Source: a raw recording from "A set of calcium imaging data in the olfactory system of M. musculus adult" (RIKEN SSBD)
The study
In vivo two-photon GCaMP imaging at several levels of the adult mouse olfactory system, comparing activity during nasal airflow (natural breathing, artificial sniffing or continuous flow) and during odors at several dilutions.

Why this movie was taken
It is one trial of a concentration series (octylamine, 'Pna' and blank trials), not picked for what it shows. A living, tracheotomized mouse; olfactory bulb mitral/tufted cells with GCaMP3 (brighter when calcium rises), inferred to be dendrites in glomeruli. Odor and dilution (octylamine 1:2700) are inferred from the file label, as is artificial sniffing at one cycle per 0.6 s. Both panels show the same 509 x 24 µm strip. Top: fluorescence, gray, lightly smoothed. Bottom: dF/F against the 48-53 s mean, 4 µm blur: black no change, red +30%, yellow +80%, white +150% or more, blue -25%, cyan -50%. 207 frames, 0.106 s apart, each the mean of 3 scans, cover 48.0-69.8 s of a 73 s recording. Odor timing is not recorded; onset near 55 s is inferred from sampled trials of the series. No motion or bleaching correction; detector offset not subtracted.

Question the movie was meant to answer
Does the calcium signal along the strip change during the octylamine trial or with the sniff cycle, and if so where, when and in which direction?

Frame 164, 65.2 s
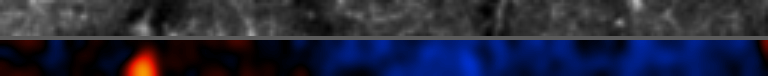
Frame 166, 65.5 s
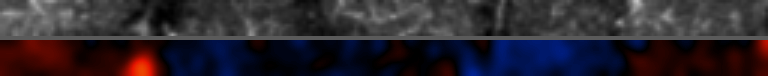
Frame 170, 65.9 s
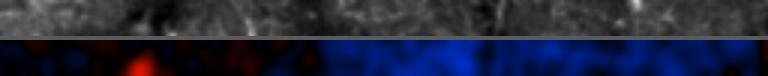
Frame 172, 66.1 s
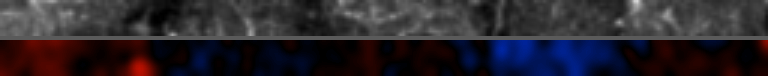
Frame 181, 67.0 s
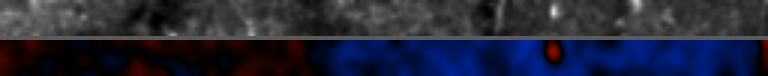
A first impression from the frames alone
The weaker responder, not the stronger one, enters a delayed, lasting depression and loses its sniff rhythm. Seen: the end glomerulus responds nearly twice as strongly but resumes its 0.6 s swings. The neighbor falls below baseline only about 2.5 s after the response ends, then stays about 5-11% low with roughly 1% swings to 69.8 s. It followed pre-odor sniffs by nearly 4%. Simple adaptation that scales with response size would predict more depression in the stronger glomerulus and an immediate onset. Inference: a delayed glomerulus-specific inhibition, slow presynaptic suppression or a hyperpolarized state of its tufts could explain this; local axial drift is not excluded.

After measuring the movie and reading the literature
Weaker glomerulus goes quiet seconds after odor ends
In one trial from one mouse, a relay unit of the smell system that an odor had excited rose slightly above rest after the odor, then about 3 seconds after the response ended dropped within a few tenths of a second to a dim state with only about a quarter of its usual sniff-locked signal, while its neighbor kept its rhythm; four other trials did not show this delayed drop, and the cause was not tested.

What speaks against a strong claim comes first. The delayed drop was seen in 1 of 5 movies, in one glomerulus of one mouse. There is no repeat of this dose, no stimulus trace, no reference fluorophore and no recording of sensory input, so odor locking and mechanism are untested. In the two stronger octylamine trials the same glomerulus is still returning from its response, so a later drop would be missed.

The event itself is real. Mitral and tufted dendrites here brighten with each artificial sniff. The neighbor (N) responds to octylamine 1:2700 at +45%, the end glomerulus (E) at +73%. After the response N dips briefly, sits near +5%, then steps down 12 points at about 64.5 s, in 4 of 4 quarters of its area and better fitted as a step than a ramp. In 8 of 8 later cycles it averages -7.6%; none of 55 pre-odor cycles is below -4.9%. Its sniff swing falls from 8.2 to 2.3 points, so rhythm is reduced, not abolished, while E's goes from 10.1 to 11.0. Preserved fine structure, tiny shifts and E's intact rhythm argue against drift and bleaching; frame averaging and blur affect both glomeruli alike.

The proposed rule fails. E, the stronger early responder, undershoots in the three other odor trials by 7 to 9%, with swings reduced, clearly after octylamine 1:300 and 1:900 and mildly after Pna. N also becomes flat (-5.2%, swing 2.9) during Pna. So post-odor dimming with weaker rhythm is not a property of the weaker responder; what is unusual is N's delay and abruptness.

Is a special inhibited state needed? Not shown. N's low level is only about 3 points under its usual between-sniff trough, so reduced sniff drive alone could dim and flatten it (inference). Level and swing correlate in N and in the mid-strip glomerulus in 5 of 5 trials, but in E in only 2 of 5. N's swing was already poorly locked during the rebound, so level and rhythm are not strictly one event. I put reduced drive at 45%, a chance slow shift at 25%, delayed active inhibition at 20%. The blank and Pna movies have 0 of 320 overlapping windows below -7%, which weakens but does not exclude chance.

The source paper, probably Iwata et al. 2017 (inferred), could not be opened. The nearest opened work shows M/T suppression accompanying reduced glutamate (PMC8059884). Left as new is one instance of a delayed post-odor step. Repeated trials with longer recording and paired sensory-axon calcium or glutamate imaging would decide.

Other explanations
1) Slow or spontaneous shift of N that fell here by chance (about 25%). For: one trial; N wanders in blank and pre-odor periods and reached -5.2% with swing 2.9 in Pna (during odor, so possibly odor-driven). Against: 0 of 320 overlapping windows in blank and Pna reach -7%; 0 of 55 pre-odor cycles do.
2) Delayed active inhibition of N, or a two-state, hyperpolarized tuft (about 20%). For: delay, step at the same frame in 4 of 4 quarters of N. Against: no direct test; size explicable by lost sniff drive; a remnant swing persists.
3) Drift, axial focus, bleaching or display (about 5%). Against: fine structure, E's intact rhythm, territory-shaped border. No calcium-insensitive reference, so a small local axial change cannot be fully excluded.
4) Rule that the weaker responder is depressed: rejected; E, the stronger early responder, undershoots in 3 of 4 odor trials.

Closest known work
Nearest opened: PMC8059884 (passages): dual glutamate and M/T calcium imaging; suppressed M/T calcium nearly always comes with reduced glutamate; attributed to adaptation, receptor-level inhibition or lost external-tufted drive; prolonged increases outlasting the odor also described. Same: M/T suppression below baseline. Left as new: only the delayed, abrupt onset after a rebound, with reduced sniff swing in one glomerulus, in one trial.
PMC4585128 (passages): 30 s odor reduces later M/T glomerular responses for minutes, attributed to sensory neurons; not resting level or sniff rhythm.
PMC5719977 (passages): mitral-cell adaptation to 40-s odors; post-odor period not described in what I read.
PMC7378796 (passages): odor-free sniff-locked calcium in OSNs and M/T cells.
PMC13116878 (passages): airflow- and OSN-driven basal glomerular activity.
PMC3610170 (passages), PMC5890244, PMC4672005 (passages): nothing matching in what I read. PMC8474650 (opened): search words not found.

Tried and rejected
- Lateral drift, bleaching, focus: not supported.
- Blank: no such state.
- Averaging and excerpting: each frame averages 3 scans (0.106 s, about 5.7 frames per sniff), which can smooth the sniff swing slightly but equally in E and before the drop; the 4-um blur can leak signal only near borders, and the change fills N's width. The baseline choice (48-53 s) sets the zero but not the step or swing. Strip projection is not involved. The excerpt ends at 69.8 s, so duration is a lower bound, and later drops in Oca300 and Oca900 would be missed.
- Leak from E could supply part of N's remnant swing (N-E slope 0.12, r = 0.33 after; 0.60, r = 0.62 before).
- Column-wise depth against odor response r = -0.34, against pre-odor swing r = -0.57 (negative r = deeper drop where larger): moderate at best, neighboring columns not independent.
- Gray-panel dF/F is about -16 to -18%, larger than the panel's -7 to -8%, because display scaling removes a floor; the true size depends on the unsubtracted offset.
- Absolute brightness across files not compared (display scaling may differ).

